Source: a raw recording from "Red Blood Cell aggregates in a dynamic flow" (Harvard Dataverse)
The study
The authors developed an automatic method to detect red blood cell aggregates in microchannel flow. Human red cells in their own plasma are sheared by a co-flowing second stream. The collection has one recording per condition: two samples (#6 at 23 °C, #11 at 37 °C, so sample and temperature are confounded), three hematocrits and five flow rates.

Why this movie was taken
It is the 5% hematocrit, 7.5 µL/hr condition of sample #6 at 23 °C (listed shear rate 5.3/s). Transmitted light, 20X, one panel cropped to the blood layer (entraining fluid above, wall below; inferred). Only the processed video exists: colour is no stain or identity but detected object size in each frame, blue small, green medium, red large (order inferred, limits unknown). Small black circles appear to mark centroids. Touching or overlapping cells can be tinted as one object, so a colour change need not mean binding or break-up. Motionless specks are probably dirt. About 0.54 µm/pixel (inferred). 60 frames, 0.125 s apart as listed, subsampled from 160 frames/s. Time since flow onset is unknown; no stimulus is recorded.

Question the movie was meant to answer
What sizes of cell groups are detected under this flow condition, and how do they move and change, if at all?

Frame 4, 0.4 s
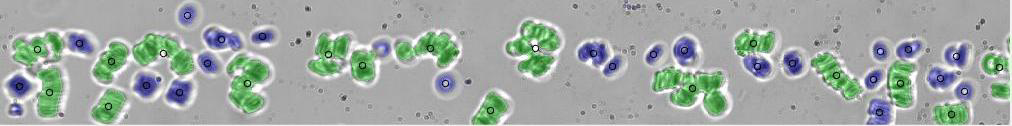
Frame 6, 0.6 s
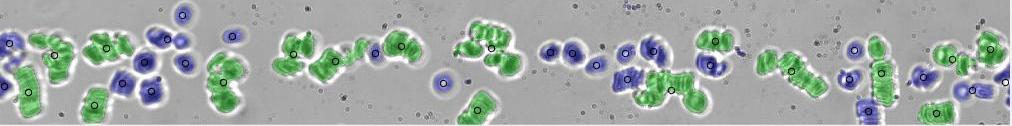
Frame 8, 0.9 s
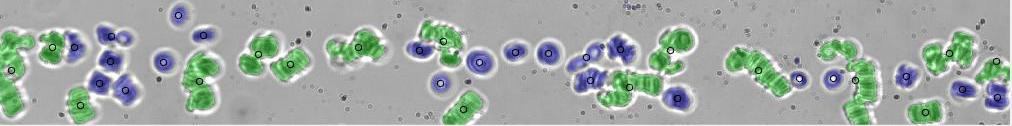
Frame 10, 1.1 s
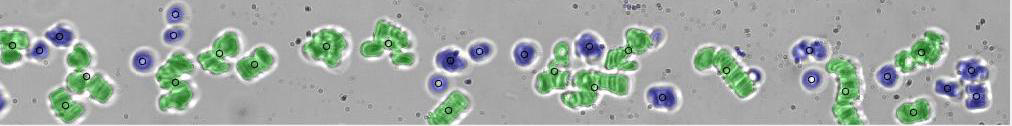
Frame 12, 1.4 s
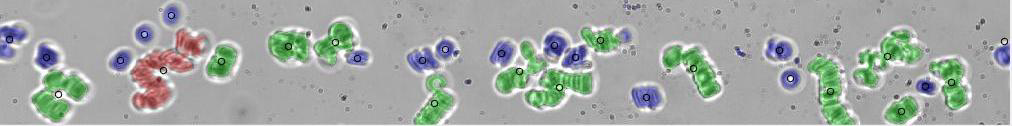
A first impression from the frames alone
A long rouleau rocks back and forth, at times turning against the visible shear. Frames: the stack leans top-downstream at about 0.4-1.3 s, is upright by 1.9 s and leans top-upstream by about 2.9-3.3 s. It is upright again at 3.8-4.0 s, leans top-downstream at 4.4-4.6 s, is upright at 5.9 s and leans top-upstream at 6.5-6.8 s. Cells farther from the wall move faster, so lateral shear should only swing the top downstream, yet two of these swings go the other way. The notes say it became more upright but not that the direction is wrong. Inference: a stack slightly tilted in depth, in strong depth shear, would wobble around the cross-stream axis (kayaking). Repeat leans are about 3.5 s apart. With an aspect ratio near 2.3, Jeffery theory gives roughly 5/s, close to the separate estimate from the flipping short stack.

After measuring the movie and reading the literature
Two red cell stacks rock against visible shear
Two stacks of red blood cells, followed across one movie, swing back and forth instead of turning one way as the visible flow would drive them, probably because the flow also changes through the unseen depth of the channel, though that cause was not directly tested.

Two things must be kept apart: the rocking, which is seen, and its cause, which is inferred.

Seen. A rouleau, a stack of red cells, moves right to left along a wall. Cells farther from the wall move faster, so the visible shear should only push a stack's top downstream. The focal stack instead goes from +49 to -33 degrees, back to +22, and again to about -25. Two of three swings run the wrong way. Contacts overlap both, and only frames 47-51 are wrong-way and contact-free. A second stack nearer the wall is cleaner: it rocks between about -50 and +57 degrees and turns 73 degrees against the shear with nothing touching it in frames 31-41. It is cut by the crop edge, so angles are approximate. Two of two stacks followed long enough rock both ways. They were not chosen at random: of 19 automatic runs, 11 turn with the shear, 4 against and 4 neither. I claim nothing for rouleaux in general.

The stacks are out of step and overall speed is steady to 2.3%, so flow pulsation is not the cause. The images are flat projections of three-dimensional motion, and that projection is the proposed cause: a stack coning around the cross-stream axis looks as if it rocks.

Inferred. Lateral shear alone cannot reverse a rigid stack's projected turning. Fits with added depth shear leave 3-5 degrees between contacts, against 17-37 for lateral shear with the stack kept side-on, and ask for depth shear of roughly 3-4.6 per second beside 1.35 lateral. The wall stack sometimes turns faster than mean lateral shear permits (8 of 46 steps). The sister paper gives a 60 um deep channel with aggregates in different planes.

Against it. No depth tilt was detected in ridges, end sharpness or halo. A fitted orbit predicted held-out frames better than a constant angle in only 2 of 4 trials and missed the phase; most of these trials cross contacts. Whole tracks leave 10-13 degrees. Angles alone cannot divide depth from lateral shear, and an end-on solution had to be ruled out by appearance. Single-cell flips were ambiguous. The listed 5.3 per second is a mid-plane lateral slope, four times my value, so the first reader's numerical match is not evidence. Local flow round the stacks was not mapped, so neighbours' wakes remain possible.

Other movies gave no clear repeat. Rocking of single red cells in shear is published; what is left as new is the same kind of motion in two intact rouleaux against a visible shear. The linked paper could not be read.

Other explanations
(a) Contacts, wakes or locally reversed lateral shear, about 20%. For: focal against swings overlap contacts f16-22 and f40-46; amplitude falls 50, 33, 22 deg; one orbit does not predict across contacts. Against: contact-free against-turning f31-41 (wall, 73 deg) and f47-51 (focal, 21 deg). Local flow around each stack was not mapped, so this is not excluded. (b) Bending or internal rearrangement of the stack, about 5%. The focal stack is visibly bent, but the whole body swings 50-100 deg. (c) Pump pulsation, <2%: speed steady to 2.3%; stacks are out of phase (f17 and f33-39 opposite directions). (d) Identity, tint or crop error, about 2%: same ridged stacks frame by frame; crop cutting biases wall-stack angles but does not create its swing. (e) Aliased one-way tumbling, <2%: steps are mostly 5-15 deg and pass slowly through upright.

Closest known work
Nearest opened: PMC8767062 (passages): single red cells viewed along the gradient rock to and fro between +/-phi by precession in linear shear. Same: rigid-like orbit seen as rocking. Different: single discs in viscous dextran, stepwise shear, no lateral shear. Left as new: the same kind of rocking in two intact rouleaux in plasma, turning against a visible lateral shear. PMC6053157 (opened by passages): same group, same kind of two-fluid device; tumbling mentioned only generally. Abstract only: PMC8000912 (non-spherical particles in square channels), PMC5869621 (confined nanorods), PMC5554189 (rouleau buckling). Classical tumbling rouleaux: from memory, a lead only.

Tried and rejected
Ridge period and end sharpness against lean: no usable signal; centroid marks and tint edges interfere. Halo and edge asymmetry at opposite swing phases: no difference, n=3-6 frames per phase. Outline length: constant but non-diagnostic for a short cylinder. Single-cell flips: 67 of 92 elongated frames flow-aligned, 8 near vertical; ambiguous, not support. A lateral-only fit without a tilt limit matched as well (rms 10.9 against 10.5) by placing the stack almost end-on with a tiny depth term; rejected because the stacks stay side-on. Held-out prediction: 2 of 4 worse than null. A first long script returned nothing.

